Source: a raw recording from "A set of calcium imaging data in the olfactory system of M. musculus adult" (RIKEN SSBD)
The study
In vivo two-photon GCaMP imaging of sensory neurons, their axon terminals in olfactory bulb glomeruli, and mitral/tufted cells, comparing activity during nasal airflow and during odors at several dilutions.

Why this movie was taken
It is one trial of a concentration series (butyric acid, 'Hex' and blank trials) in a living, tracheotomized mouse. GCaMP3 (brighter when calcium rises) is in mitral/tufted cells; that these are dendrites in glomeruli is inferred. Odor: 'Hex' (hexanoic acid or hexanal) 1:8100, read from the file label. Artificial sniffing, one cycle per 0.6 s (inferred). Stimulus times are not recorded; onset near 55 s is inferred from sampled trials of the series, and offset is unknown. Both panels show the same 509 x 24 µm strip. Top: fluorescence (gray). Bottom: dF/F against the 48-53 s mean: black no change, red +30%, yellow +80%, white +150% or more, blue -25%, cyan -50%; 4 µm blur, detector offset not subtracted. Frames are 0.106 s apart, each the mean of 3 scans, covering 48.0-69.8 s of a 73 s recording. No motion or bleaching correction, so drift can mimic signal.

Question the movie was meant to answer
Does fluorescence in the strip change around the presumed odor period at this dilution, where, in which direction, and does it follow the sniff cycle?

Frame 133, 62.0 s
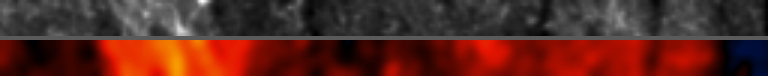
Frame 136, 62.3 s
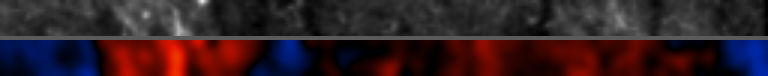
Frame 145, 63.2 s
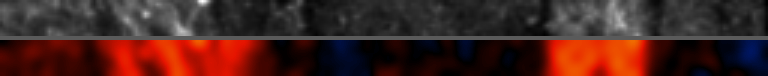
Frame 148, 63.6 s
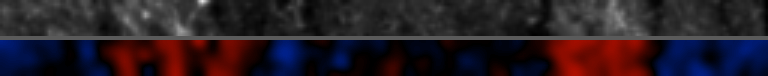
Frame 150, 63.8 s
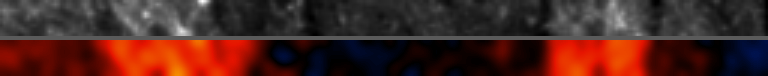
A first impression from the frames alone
The tufts most excited by 'Hex' are not the ones that pulse afterwards, so late activity does not scale with the odor response. During the odor the region nearest the middle reaches about 140% or more, while the bright far region across the gap is clearly weaker, near 80% and sagging to about 50%. After the odor the ranking reverses. At 62.9-64.2 s the bright far region pulses to 30-40% while the region nearest the middle is near baseline, with a sharp edge at the gap. The compartment beyond the last gap also responds strongly to odor but is at or below baseline at 63.6-64.7 s. Residual odor acting on the same receptors should preserve the odor ranking unless adaptation differs strongly between glomeruli. The reversal therefore favors a glomerulus-specific off or rebound process, such as release from inhibition or changed tufted-cell excitability, or a different chemical left in the line. The notes describe both epochs but do not draw out this reversal.

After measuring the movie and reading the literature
One weaker odor responder stays active afterwards
In one of two trials with the same odor, a smell-processing patch that responded only moderately stayed active after the odor ended, while a neighbor that had responded more strongly dropped almost to its starting level; what causes this was not tested.

Three tests needed to settle the mechanism could not be run: a repeat of this dilution, imaging of sensory axon terminals, and a vapor trace. What follows is a real pattern in one trial with an untested cause.

The strip crosses several glomeruli, taken to show mitral/tufted dendrites. In 'Hex' 1:8100 the region nearest the middle (E) averages +106% during odor, the bright far region (F) +63%, and the one beyond the last gap (G) +98%. Between 62.8 and 65 s F is at +27% and E and G are at baseline. Both strip halves agree, all 25 border shifts and all tested offsets keep the order, and nothing moves sideways. Averaging three scans, blurring or the baseline division cannot account for it.

The general title does not hold. Only 2 of 5 clear region pairs are inverted, both through F. The reversal is found in 1 of 2 Hex trials and in none of the other three movies; in Hex 1:2700, 0 of 7 clear pairs are inverted. Over nine regions later level even correlates with odor response (0.43, then about 0.75). What does recur, in 4 of 4 odor trials, is that some regions with matched odor responses end at different levels, for instance E and G in Hex 1:2700. Butyric regions are less certainly matched.

F does not begin pulsing after odor. Its sniff ripple was there before, doubles, and rides on a raised level.

The reader favors release from inhibition. For it, F is suppressed in the blank and overshoots, and keeps its air-driven phase. Against it, that overshoot is small and brief, and at 1:2700 F dips further after odor yet only returns to baseline. I prefer lingering odor with unequal adaptation, at about 45%. G pulses some 40-90 degrees behind F before odor, moves during it and stays moved afterwards in both Hex trials, but not in the blank, as if still under odor influence. Several measurements oppose me: G's after-level differs threefold between dilutions despite equal odor responses, F's decline during odor is as steep as E's, stronger odor leaves less in F, and F's own phase is uninformative. Persistent bulb activity (about 23%) could give the same phase result.

The reader's premise, that residual odor must keep the odor ranking, is weak, because concentration-dependent adaptation differing among glomeruli is published for the input to these dendrites (PMC8059884), the nearest paper that I opened. Afterimages and persistent mitral discharge are known by title only. The likely source paper was not available. I score this as a single-trial case of a known kind.

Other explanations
1. Persistent mitral/tufted activity (afterimage), about 23%. For: lasts at least 7 s in F, confined by gaps; odor-shifted phase of G outlasts odor. Against: nothing specific; not separable from input in this movie.
2. Off/rebound from release of inhibition (the reader's preference), about 15%. For: in the blank F is suppressed (-0.11) in the stimulus window and overshoots by 0.06-0.07 afterwards; in 1:8100 F rises from 0.15 to 0.24-0.29 within two sniffs of its minimum; F keeps its air-driven phase, as restored input would. Against: the blank overshoot is over in about 2 s, and in 1:2700, where F falls to -0.12 just after odor, it only returns to baseline.
3. Other chemical or carry-over in the line or from earlier trials, about 10%. Trial order and vapor unknown; not testable.
4. Focus change, about 4%. For: F's texture correlation with baseline is slightly lower late (0.974) than in 1:2700 (0.996). Against: zero lateral shift, sharp glomerular borders, doubled ripple.
5. GCaMP decay, about 3%. Against: F stays flat to 69.8 s and B, E, G rise again.

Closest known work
Nearest opened: PMC8059884, glutamate input to mitral/tufted dendrites in mouse glomeruli. Same: adaptation differs by glomerulus, odor and concentration; some signals return slowly after offset. Differs: passages read do not rank glomeruli during versus after odor. What is left as new: only this one-trial E/F reversal, and G's sniff phase staying shifted after odor.
Others opened. PMC3578271: OFF responses and variable rebound, but in juxtaglomerular neurons. PMC6397952: mitral/tufted cells sensitive to concentration decrements; spikes, sniff scale. PMC11908152: mitral/tufted glomeruli often respond less at higher concentration, as F does here; no after-period in passages read. PMC4585128: peripheral adaptation for minutes with relative glomerular responses kept, which differs from this reversal. PMC13116878: airflow-driven, glomerulus-specific basal activity.
Not opened, known from titles in a check's reference list: PMC3761593 (Patterson, Lagier and Carleton 2013, odor representations persist as an afterimage; not in open collection) and Matsumoto et al. 2009 (odor-induced persistent discharge of mitral cells). These may already cover the effect.

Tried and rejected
Projection, averaging and excerpting: each frame is the mean of 3 scans (0.106 s, under a fifth of a sniff), which damps ripple alike in all regions and cannot reorder means lasting seconds. The 4 µm blur (about 18 movie pixels) is far narrower than E or F, and the unblurred-scale gray panel and 25 of 25 border shifts give the same order. Dividing by 48-53 s could inflate dim E, but absolute gray also reverses and all offsets do. The excerpt ends at 69.8 s, so duration is a lower limit; stimulus times are inferred, so 'after odor' rests on the collapse at about 61.5 s. One optical plane: out-of-focus tissue cannot be excluded.
Also rejected: lateral drift; saturation; mere return of F's former ripple (level is raised by about 0.3); blank response as sole cause. My earlier statement that F's after-level tracks its odor response is narrowed to two Hex trials and contradicted by G.

